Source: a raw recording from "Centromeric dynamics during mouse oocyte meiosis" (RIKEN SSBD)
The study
The collection holds confocal time-lapses of mouse oocytes in meiosis, on SUMO, PIAS ligases, Sgo2 and PP2A at centromeres, and on centromeric cohesion. Sgo2 is a shugoshin, a family known for protecting cohesion at centromeres.

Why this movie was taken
It is one of several similar recordings of oocytes expressing Sgo2-SunTag, a tag that makes Sgo2 visible; nobody selected it for what it shows. No drug or other treatment is stated. Left panel: fluorescence, Sgo2-SunTag in green and H2B-mCherry (chromosomes) in magenta, a maximum projection of 10 planes 2.5 µm apart, so depth is lost and objects can overlap. Right panel: transmitted light, middle plane only. 0.085 µm per pixel, field 30 µm; 141 frames about 2.1 min apart, 0 to 293.9 min. Time zero is the start of filming; the meiotic stage then is not recorded. Images are smoothed, gamma 0.8, with fixed contrast per channel; bleaching is uncorrected and weak green may be mostly background. Jumps of the whole field are probably re-centring.
Question the movie was meant to answer (inferred): where is Sgo2 relative to the chromosomes, and do its position and signal change over time as the chromosomes move?

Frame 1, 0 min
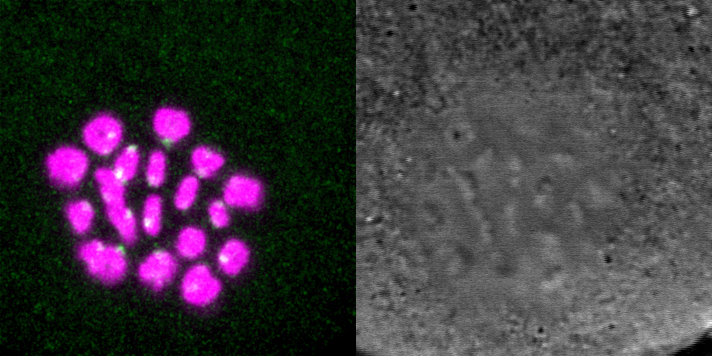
This is a mouse oocyte in meiosis, a cell that must divide twice without replicating its DNA in between. In meiosis I, 20 bivalents, each a pair of homologues held together by crossovers and arm cohesion, attach to a spindle. Separase then cleaves arm cohesin, while centromeric cohesin must survive to keep sister chromatids paired until meiosis II. From other work, Sgo2 provides that protection by recruiting the phosphatase PP2A, which keeps the cohesin subunit Rec8 resistant to cleavage. The recording follows where Sgo2-SunTag sits, and whether that changes as the chromosomes move.

The chromosomes are already condensed and individually resolved. I count about 17 bodies, at least two of which look like overlapping neighbours, so the number fits 20 bivalents, though 20 metaphase II sister pairs would fit too. They lie in a loose rosette inside a smooth, granule-poor zone in transmitted light, probably the spindle region viewed roughly along its axis. I favour prometaphase or metaphase I, without proof. Sgo2 is concentrated in small foci on many chromosomes, some at their ends, as expected for mouse centromeres, which lie near chromosome ends. One short chromosome carries foci at both ends, suggesting the paired centromeres of a bivalent. No separation is under way.

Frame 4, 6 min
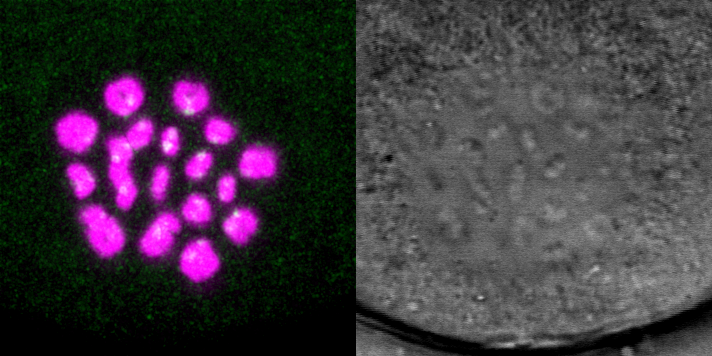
The chromosomes keep their rosette, each staying among the same neighbours while it tilts and jostles in place. That suggests they are already held within a spindle and rocking on their attachments, though microtubules are not visible. The group shifts by about 2 µm, but the oocyte's edge shifts in the same direction, so this is mostly movement of the field rather than spindle migration.

One body at the rosette's rim becomes two-lobed, probably an overlapping neighbour coming into view and not homologues separating. A small central chromosome carries Sgo2 foci near both ends at 2 min, then appears shorter, with the foci closer together, as if tilting toward the viewing axis. This modestly supports paired bivalent centromeres.

Sgo2 remains in small foci on many chromosomes. Individual foci brighten and fade, but not in step, so rotation, overlap and noise can explain this without Sgo2 loading or loss.

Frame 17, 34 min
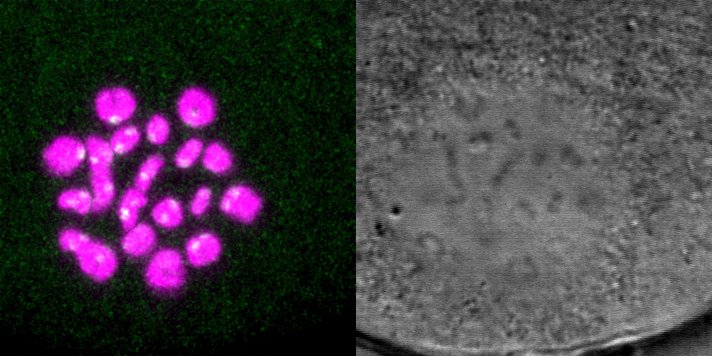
The oocyte keeps its chromosomes together as a linked set, with no sign of anaphase in this half hour. By 15 min, two large bodies near the rosette's rim have each opened into two that stay beside each other, bringing my count to about 20 if the long body is an overlapping pair. Overlapping neighbours therefore explain these changes better than separating homologues. The total still fits both meiotic stages, but dim centres in some large rim chromosomes hint at ring-shaped bivalents with two crossovers.

The rosette stays about 18 µm wide with its interior occupied, while chromosomes on one side gradually sweep 10–20° around its centre. Probably the spindle is swivelling slightly as chromosomes shift within a plate seen nearly end-on.

Sgo2 foci persist, many within the chromosome outlines, as expected if centromeres face poles above and below. Their brightness still shows no shared trend; planes 2.5 µm apart can miss small foci.

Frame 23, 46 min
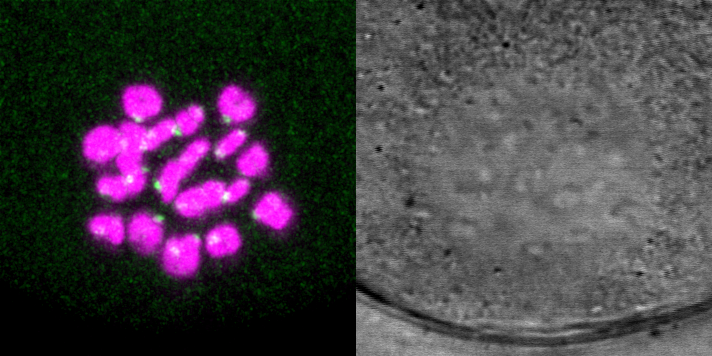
The oocyte's whole chromosome set now appears to tilt, showing the paired Sgo2 sites from the side. From about 36 to 40 min, Sgo2 foci that had lain within chromosome outlines emerge at their edges, and they stay there. On chromosome after chromosome they share one axis: several small chromosomes carry a focus at each end, roughly 2–3 µm apart, while others show a focus on just one side. The rosette narrows by roughly a tenth or more along that axis but hardly across it, and neighbours overlap more. Unrelated rotations of single chromosomes would not produce this shared pattern, so the spindle axis is probably leaning into the image plane.

Such separated centromeres favour bivalents, with homologues pulled toward opposite poles, over metaphase II sister pairs, so meiosis I is now the better reading. Homologues have not separated. The foci look clearer largely because they leave the bright chromatin, so I cannot infer Sgo2 loading.

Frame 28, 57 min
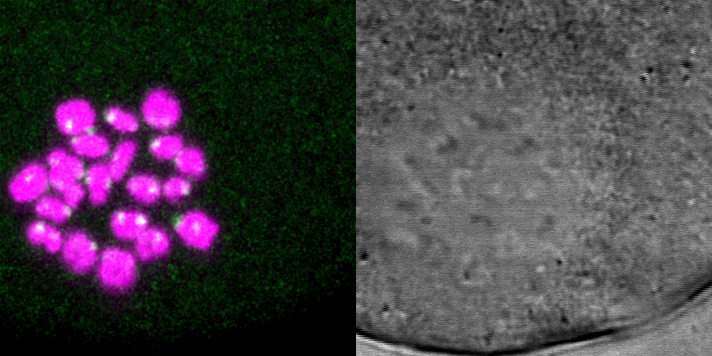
The oocyte stays before anaphase, and its spindle probably changes the direction of its lean. On several small chromosomes the long axis, often marked by Sgo2 at one or both ends, swings by about 30–45° over 11 min, while the rosette itself barely turns. A spindle viewed nearly end-on would do this: a small wobble of its poles greatly changes the direction in which the bivalents project. Some small chromosomes also look shorter and gaps open between neighbours, so the lean seen at 46 min has probably partly relaxed. Two long central chromosomes do not follow the swing, so the bivalents are not perfectly aligned.

The long body resolves into two neighbours by 48 min, and by 57 min I count about 20 bodies, as expected for a complete set of bivalents. The set moves about 6 µm together with the oocyte's edge and clear zone, so this is mainly whole-cell drift. Individual Sgo2 foci flash and fade within a frame or two, without a shared trend.

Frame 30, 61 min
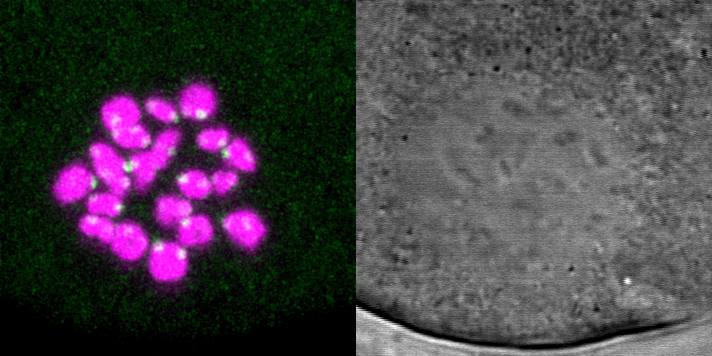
The oocyte remains before anaphase, and the Sgo2 sites now suggest how the larger bivalents are arranged: centromeres facing the middle of the rosette, arms pointing outward. By 61 min, four large rim chromosomes, on different sides of the rosette, carry Sgo2 on their inner edges, one of them with two foci about 2 µm apart, probably its homologous centromeres. In earlier studies of mouse oocytes, prometaphase bivalents form a similar belt around the spindle, with arms outward. This radial pattern weakens my reading of one-sided foci at 46 min as evidence for a shared lean, though lean can still explain aligned two-ended foci.

About 20 bodies keep their neighbours, while a few tilt individually; the 3–4 µm displacement follows the oocyte's edge. A small upper chromosome shows Sgo2 at one end through 59 min, then mainly at the other at 61 min. Probably both ends hold centromeres that pass in and out of sampled planes, so this is not evidence of Sgo2 relocating.

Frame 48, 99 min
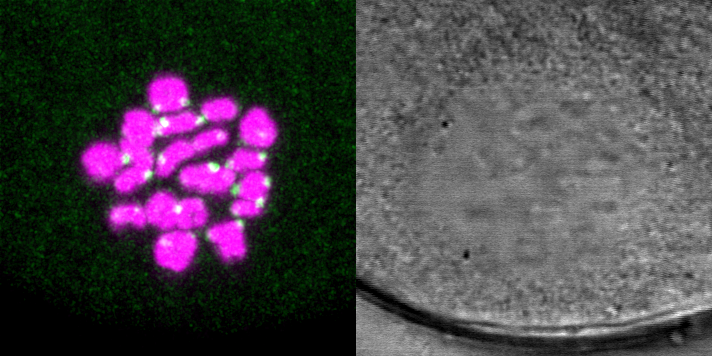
The oocyte is still before anaphase, and its spindle axis probably leans into view again after a more end-on phase. Until about 80 min the set is open, and several small chromosomes look rounded, with Sgo2 inside their outlines. From 86 to 99 min they lengthen along one roughly shared direction and Sgo2 emerges at their ends, which revives the shared lean I had weakened at 61 min. The outline of the whole set adds no support: it shrinks by about 7% both along and across that direction, so the chromosomes may also be drawing slightly together.

One large rim chromosome links the two ideas: its two Sgo2 foci stay on its inner edge, arms outward, but move from about 1.5 to 2 µm apart between 80 and 97 min, along the shared direction. These are probably homologous centromeres facing opposite poles. Tilt would separate them in projection, and real stretching by the spindle could contribute; these frames cannot tell the two apart.

Several foci look brighter by 92–99 min as they clear the chromatin, so Sgo2 recruitment cannot be inferred. The set still totals about 20, allowing for overlaps.

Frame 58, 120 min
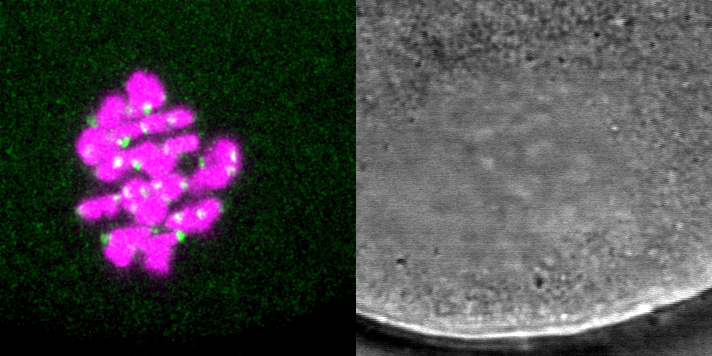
The oocyte is still before anaphase, and its spindle axis probably leans further into view, continuing the tilt described at 99 min. The chromosome set narrows only slightly to 105 min, then steeply, from roughly 16 µm at 99 min to 12–13 µm by 115 min, while staying about 17 µm across the other direction. It reopens slightly by 120 min. The narrowing runs roughly along the direction in which the small bivalents lie, and they now stack nearly parallel, several carrying Sgo2 at one or both ends. A disc or belt of chromosomes turning edge-on would look this way; chromosomes congressing into a flatter plate could add to it. Separating homologues would instead lengthen the set along this direction.

Sgo2 stays in discrete foci at chromosome tips and inner edges, with more now overlying the crowded centre. Individual foci flare, such as one at the tip of a side chromosome at 115 min. Over the two hours so far the foci have gained roughly a third in displayed brightness, and the cytoplasm about a quarter, so a growing supply of tagged protein probably explains most of the rise, without specific recruitment. Overlap now prevents a reliable count. The set keeps its distance from the nearby cortex, so no migration toward it is evident.

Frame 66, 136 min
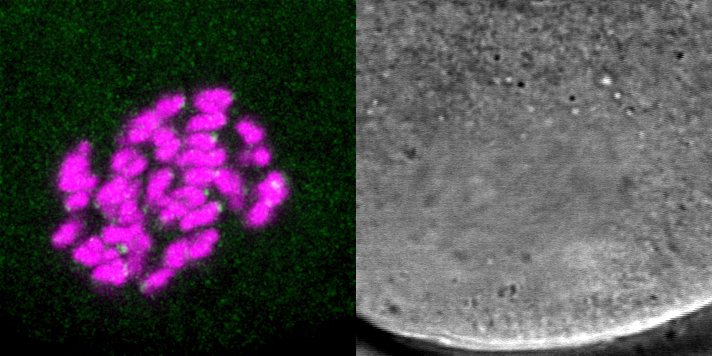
The oocyte enters anaphase I: the links between homologues give way, and the set of about 20 bodies becomes well over 30 smaller ones within about 4 minutes. Until 130 min the bivalents only jostle, still stacked nearly parallel. By 134 min large and small bodies alike have split across the set, and by 136 min it has lengthened from about 16 to 20 µm, mainly along the direction in which the small bivalents lay. Such synchrony suggests separase cleaving arm cohesin everywhere at once. Two fully overlapping groups would look this crowded on a tilted spindle, so I cannot count dyads or verify that all sisters stay paired.

Sgo2 is still bright in foci at 130 min, and at 134 min some mark the tips of separating chromosomes, as if centromeres lead. By 136 min most are faint, the first shared decline. Bleaching is too gradual to explain it; Sgo2 probably leaves or disperses, though missed planes could contribute. Centromeric protection may no longer depend on abundant Sgo2 once cleavage is over.

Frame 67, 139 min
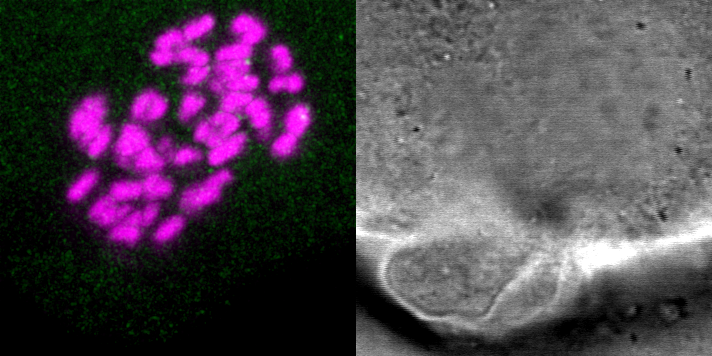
The oocyte is pulling its homologues further apart, and the nearby cortex is probably starting to form the first polar body. The two sides of the chromosome set draw about 2 µm further apart in 2 min, beyond their shared field displacement, and gaps open between them. A few bodies still lie between the two sides; with a tilted spindle, projection could place them there without true lagging.

The cell edge, smooth at 136 min, now bulges into two rounded, membrane-bound lobes beside the nearer chromosome group. In earlier work, chromatin close to the cortex remodels actomyosin there, so pressure could push cytoplasm out where the cortex weakens. Blebbing is an alternative, and a shifted focal plane could exaggerate how suddenly the lobes appear. No chromosome is clearly inside them.

At 136 min, residual Sgo2 still marked the poleward tips of several chromosomes, supporting centromere-led movement. Most foci are now fainter or gone, strengthening the reading of a shared decline.

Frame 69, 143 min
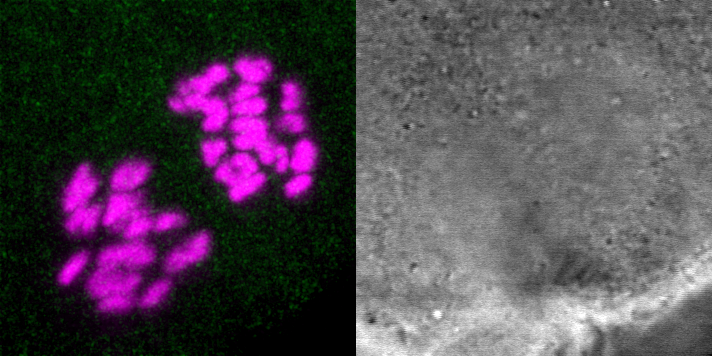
The oocyte has now separated its homologues into two distinct sets. Their centres move from about 11 to 14 µm apart in 4 minutes, and a chromosome-free gap of about 3.5–4 µm opens between the nearest edges. The bodies that lay between the sets at 139 min have joined one or the other, so projection or slightly late movement explains them better than persistent lagging. The gap could widen through kinetochore-fibre shortening, spindle elongation or both; the spindle itself is unseen.

In the set farther from the cortex I count about 19 bodies, close to the 20 dyads expected if sister chromatids stay paired. The nearer set overlaps too much to count. Sgo2 foci are now essentially undetectable on both, so any remaining centromeric cohesion does not require visible Sgo2, although weak signal could be missed. Loss from the pericentromere at exit from meiosis I is also described for endogenous Sgo2 (PMC12436617).

By 141 min the two cortical lobes have given way to one broad bulge beside the nearer set, still without chromosomes inside; field movement then hides most of it.

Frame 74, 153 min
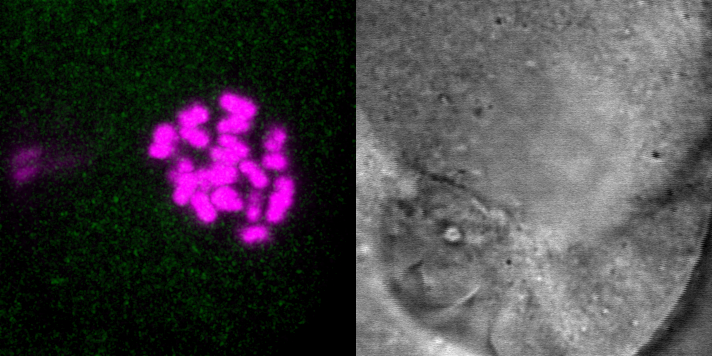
The oocyte is probably dividing its cytoplasm between the two homologue sets, but these frames do not show which set will go to the first polar body. The set nearer the cortex dims body by body from 145 min, starting on the side facing the cell edge, until one faint patch remains at 153 min. Meanwhile the other set stays bright, so bleaching or chromatin loss fits poorly; the fading set is more likely moving out of the 25 µm stack as the cell or spindle tilts. Its disappearance is therefore not evidence that it is being expelled.

Beside it, a dark, membrane-like boundary appears from 149 min between the clear zone and a rounded compartment, now about 11 µm across, while a second cortical bulge enlarges. These suggest furrowing and cortical outflow, but I cannot tell which compartment will hold which chromosomes, or whether cytokinesis is complete.

The set still in view stays about 12 µm wide, with roughly 20 bodies. Some look V-shaped, perhaps dyads with splayed arms joined at centromeres, though neighbours could overlap. They have not decondensed. No clear Sgo2 foci return.

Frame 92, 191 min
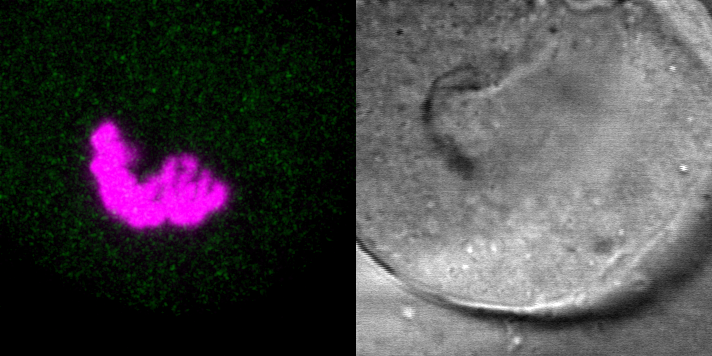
The homologue set still in view stays condensed and gathers into a compact, curved mass, as expected of chromosomes passing from meiosis I to II without decondensing into a nucleus. Between 153 and 166 min the round array of dyads becomes an open cup: bodies along one edge merge while those opposite dim. The last trace of the other set leaves view after 160 min, and the rounded compartment leaves the transmitted-light plane. Probably the whole oocyte rolls, turning a disc seen face-on toward its side.

Tilt alone does not explain what follows. The cup spans about 15 µm at 166 min but 13 µm by 191 min, its gaps closing mostly by 178 min, so the dyads probably cluster, as in telophase, though further turning could contribute. Rod-like projections, probably arms, still point into the hollow. No second spindle can be inferred yet, overlap prevents counting, and Sgo2 foci remain absent.

By 191 min the cytoplasm around the set has a tightly curved edge, roughly 15 µm in radius, so this may be the smaller daughter cell; a shallow cut through the oocyte is still possible. A dark arc near the set may be a membrane between the two daughters, but completed cytokinesis remains unproven.

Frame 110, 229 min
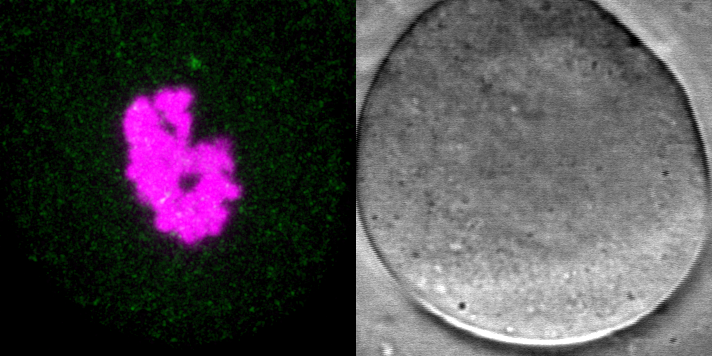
A little Sgo2 is returning to a chromosome set that probably lies in the first polar body. Until 210 min the set remains a tight curved mass with almost no spots. From about 214 min small Sgo2 spots multiply over chromatin, including one at an edge, and they persist to 229 min while background speckle away from it shows no such increase. Faint recruitment to centromeres fits this better than noise, although overlap hides their exact position. The delay after homologue separation, about 80 min, matches the 80–90 min seen in two other oocytes of this collection, and endogenous Sgo2 is likewise recruited again as oocytes progress to metaphase II (PMC12436617).

From 216 min the mass loosens along its inner side, and by 223 min rod-like bodies, probably chromosome arms, reach into the hollow. By 229 min it is about 9 by 14 µm, with its hollow mostly covered; rotation surely contributes, and no spindle is visible.

The surrounding outline closes to about 29 µm across, and the cytoplasmic Sgo2 haze, projected through 25 µm of depth, ends at the same edge. A shallow cap of a full-sized oocyte would show cytoplasm beyond it, so a large polar body fits better. A Sgo2-channel spot without chromatin recurs near the compartment's edge from about 197 min, so it is not a centromere; it may mark a remnant of the bridge between the cells. Individual dyads still cannot be counted.

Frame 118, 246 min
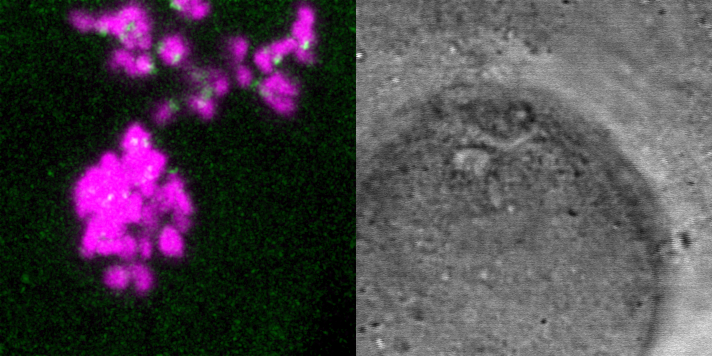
Sgo2 is back on the chromosomes after meiosis I, most clearly in a second chromosome set that enters view between 239 and 246 min. That set is scattered into separate bodies, many carrying discrete Sgo2 foci, as expected of dyads reassembling on a meiosis II spindle, where sisters need cohesion again. When it regained Sgo2 is unknown, because it was probably out of the stack since 160 min. The rolling cells or a shifted focal plane, not chromosome migration, best explain its sudden arrival.

The familiar compact set lies within a rounded outline about 29 µm across, sharp until 239 min; the scattered set lies at or beyond that outline's edge, in cytoplasm with its own Sgo2 haze. An oocyte is usually much wider than this outline, so the compact set is probably the polar body's and the scattered set the oocyte's.

The compact set also loosens, with rim bodies separating by 244 min and small Sgo2 spots recurring over it, strengthening the faint return noted at 229 min. Its dense chromatin could mask more Sgo2.

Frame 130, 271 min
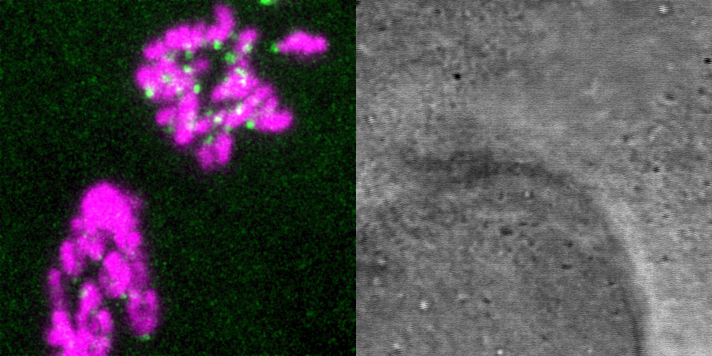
The oocyte is probably assembling its meiosis II chromosome belt. Between 246 and 260 min the scattered set gathers from about 20 µm across to a ring about 14–15 µm wide, then holds that width as its hollow partly fills. Many Sgo2 foci face the hollow with arms pointing outward, a centromere-in arrangement like the meiosis I belt at 61 min. One body is left about 3.5 µm outside at 258–262 min and closes to under 2 µm by 271 min, its Sgo2 focus facing the set, as if its centromere is leading it in; turning of the set could contribute. Another shows two lobes flanking one focus at 254 min, consistent with sisters joined at their centromere.

Sgo2 is clearly present here, but chromatin brightens too, so better sampling may explain much of its apparent rise.

The ring lies in a granule-poor area beyond the rounded outline, as a meiosis II spindle in the oocyte would. The polar body's set lengthens to about 16 µm and opens gaps, without organising a clear ring. It carries about half as many clear Sgo2 foci, and its brightest reach roughly 60% of the ring's, although its H2B signal is just as bright, so poorer sampling does not readily explain the difference.

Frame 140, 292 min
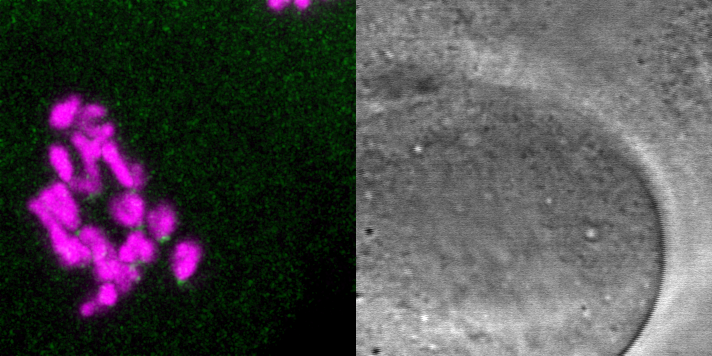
The oocyte appears to be finishing its gathering of chromosomes for meiosis II: the stray body closes its last 2 µm and joins the ring by 275–277 min, as the hollow fills. This fits congression, though turning could contribute. Bright Sgo2 foci persist as the set leaves view, so metaphase II alignment and the usual arrest remain unconfirmed.

The polar body's set instead loosens. Its dense cap opens from 281 min, and by 292 min I count about 18 bodies spread over some 18 µm, closer to 20 dyads than 40 separated chromatids. One lies apart, its Sgo2 focus facing away from the set, unlike the oocyte's centromere-in ring, so the polar body probably lacks comparably organised spindle forces.

Small Sgo2 foci recur at chromosome ends, strengthening the case for weak centromeric recruitment here. They stay little more than half as bright as the oocyte's even on separated bodies, making my earlier masking explanation less likely. The Sgo2 haze in the surrounding cytoplasm is also dimmer, by about a third or more, than around the oocyte's set, so limited protein supply is a good candidate. Weaker kinase signalling could add to it but is not measured.

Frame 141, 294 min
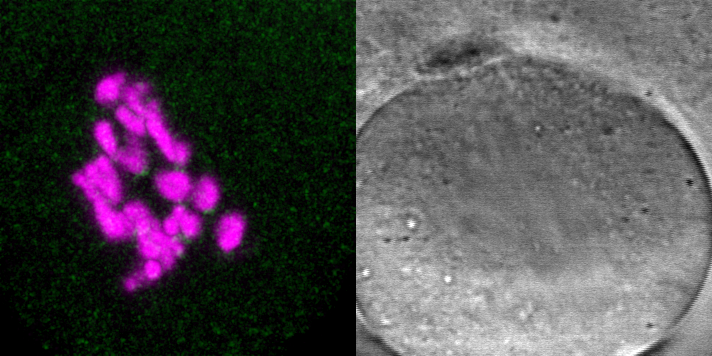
The polar body's chromosomes stay condensed and loosely scattered, with no sign of gathering into a ring or of sister separation. The set and the rounded outline shift together by about 4 µm, so this is whole-cell or field movement. Bodies tilt slightly within it: one branched mass resolves into separate rods, and a two-lobed body looks more V-shaped, perhaps one dyad with splayed arms. The outlying body stays apart.

Its Sgo2 focus nearly disappears and a neighbour's dims, while another at an inner chromosome edge persists. One frame of fading is within the usual flicker, so weak Sgo2 retention remains the better reading. The outline is about 30 µm across, large for a first polar body, so its identity remains probable.

Overall, Sgo2 marked meiosis I centromeres, fell at anaphase and later reappeared, more clearly on the presumed oocyte's set. That set is now outside the field, leaving metaphase II arrest and completed cytokinesis unconfirmed.

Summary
The oocyte must separate homologues in meiosis I while keeping sister chromatids paired for meiosis II. In other work, Sgo2 supports this by recruiting PP2A, which shields centromeric Rec8 from separase (PMC5612927). Until about 130 min, around 20 bodies, best read as bivalents, rocked within a belt whose spindle axis probably tilted repeatedly. Sgo2 marked their ends and inner edges. By 134–136 min they split almost synchronously, suggesting separase activation, and Sgo2 fell. By 143 min two sets lay about 14 µm apart, one with about 19 bodies, and the cortex bulged beside the other, which then left view. The set still in view clustered into a compact mass by 191 min without decondensing, and by 229 min lay in a closed compartment about 29 µm across, probably a large first polar body. Small Sgo2 spots returned to it from about 214 min. Between 239 and 246 min a second set appeared, probably the oocyte's, carrying brighter Sgo2 foci, and it gathered into a ring by 260–277 min. The polar body's set loosened and scattered by 292 min with weaker Sgo2. Metaphase II arrest and complete cytokinesis were not confirmed.

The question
The movie answers this partly. Before anaphase, Sgo2 sits in small foci at chromosome ends or inner edges, consistent with centromeres, although no centromere marker is present (0, 57 and 61 min). As the chromosomes tilt, the foci move with them, without evidence of relocation. Foci and cytoplasm brighten together by roughly a quarter to a third over the first two hours, probably from a growing supply of tagged protein. The signal changes most clearly at anaphase: bright at 130 min, mostly faint by 136–139 min and undetectable by 143 min. Weak foci return to the compact set from about 214 min, some 80 min after separation; distinct foci are present on the second set at 244–277 min, but the time of their return is unknown because that set was out of view. Two other oocytes of the collection lose Sgo2 at anaphase and regain it 80–90 min later. Plane spacing, overlap and bleaching prevent precise quantification.

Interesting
First, Sgo2 falls within minutes of homologue separation. Protection may become dispensable once separase has acted, or Sgo2 may disperse or be degraded. I am confident of the decline, which also occurs in other oocytes of the collection, but not of its cause. Finer z-sampling with a centromere marker and a separase sensor would order the events; non-degradable Sgo2 would test degradation.

Second, sister sets from one division differ: one forms a ring with bright Sgo2, the other scatters with fewer and dimmer foci. The cytoplasm around the scattered set is also poorer in Sgo2, so limited supply may contribute, alongside weak spindle forces or kinase signalling. Two other oocytes show the same contrast between oocyte and polar body, so my confidence is moderate, although the outline here, about 30 µm across, is large for a polar body. Whole-cell imaging with tubulin and membrane markers would test this.

Third, larger bivalents place Sgo2 toward the belt's middle, arms outward, and the second set repeats this in its ring. Arm-directed forces or spindle geometry could sort them. I am moderately confident; disrupting chromokinesins while tracking centromeres in 3D would test it.

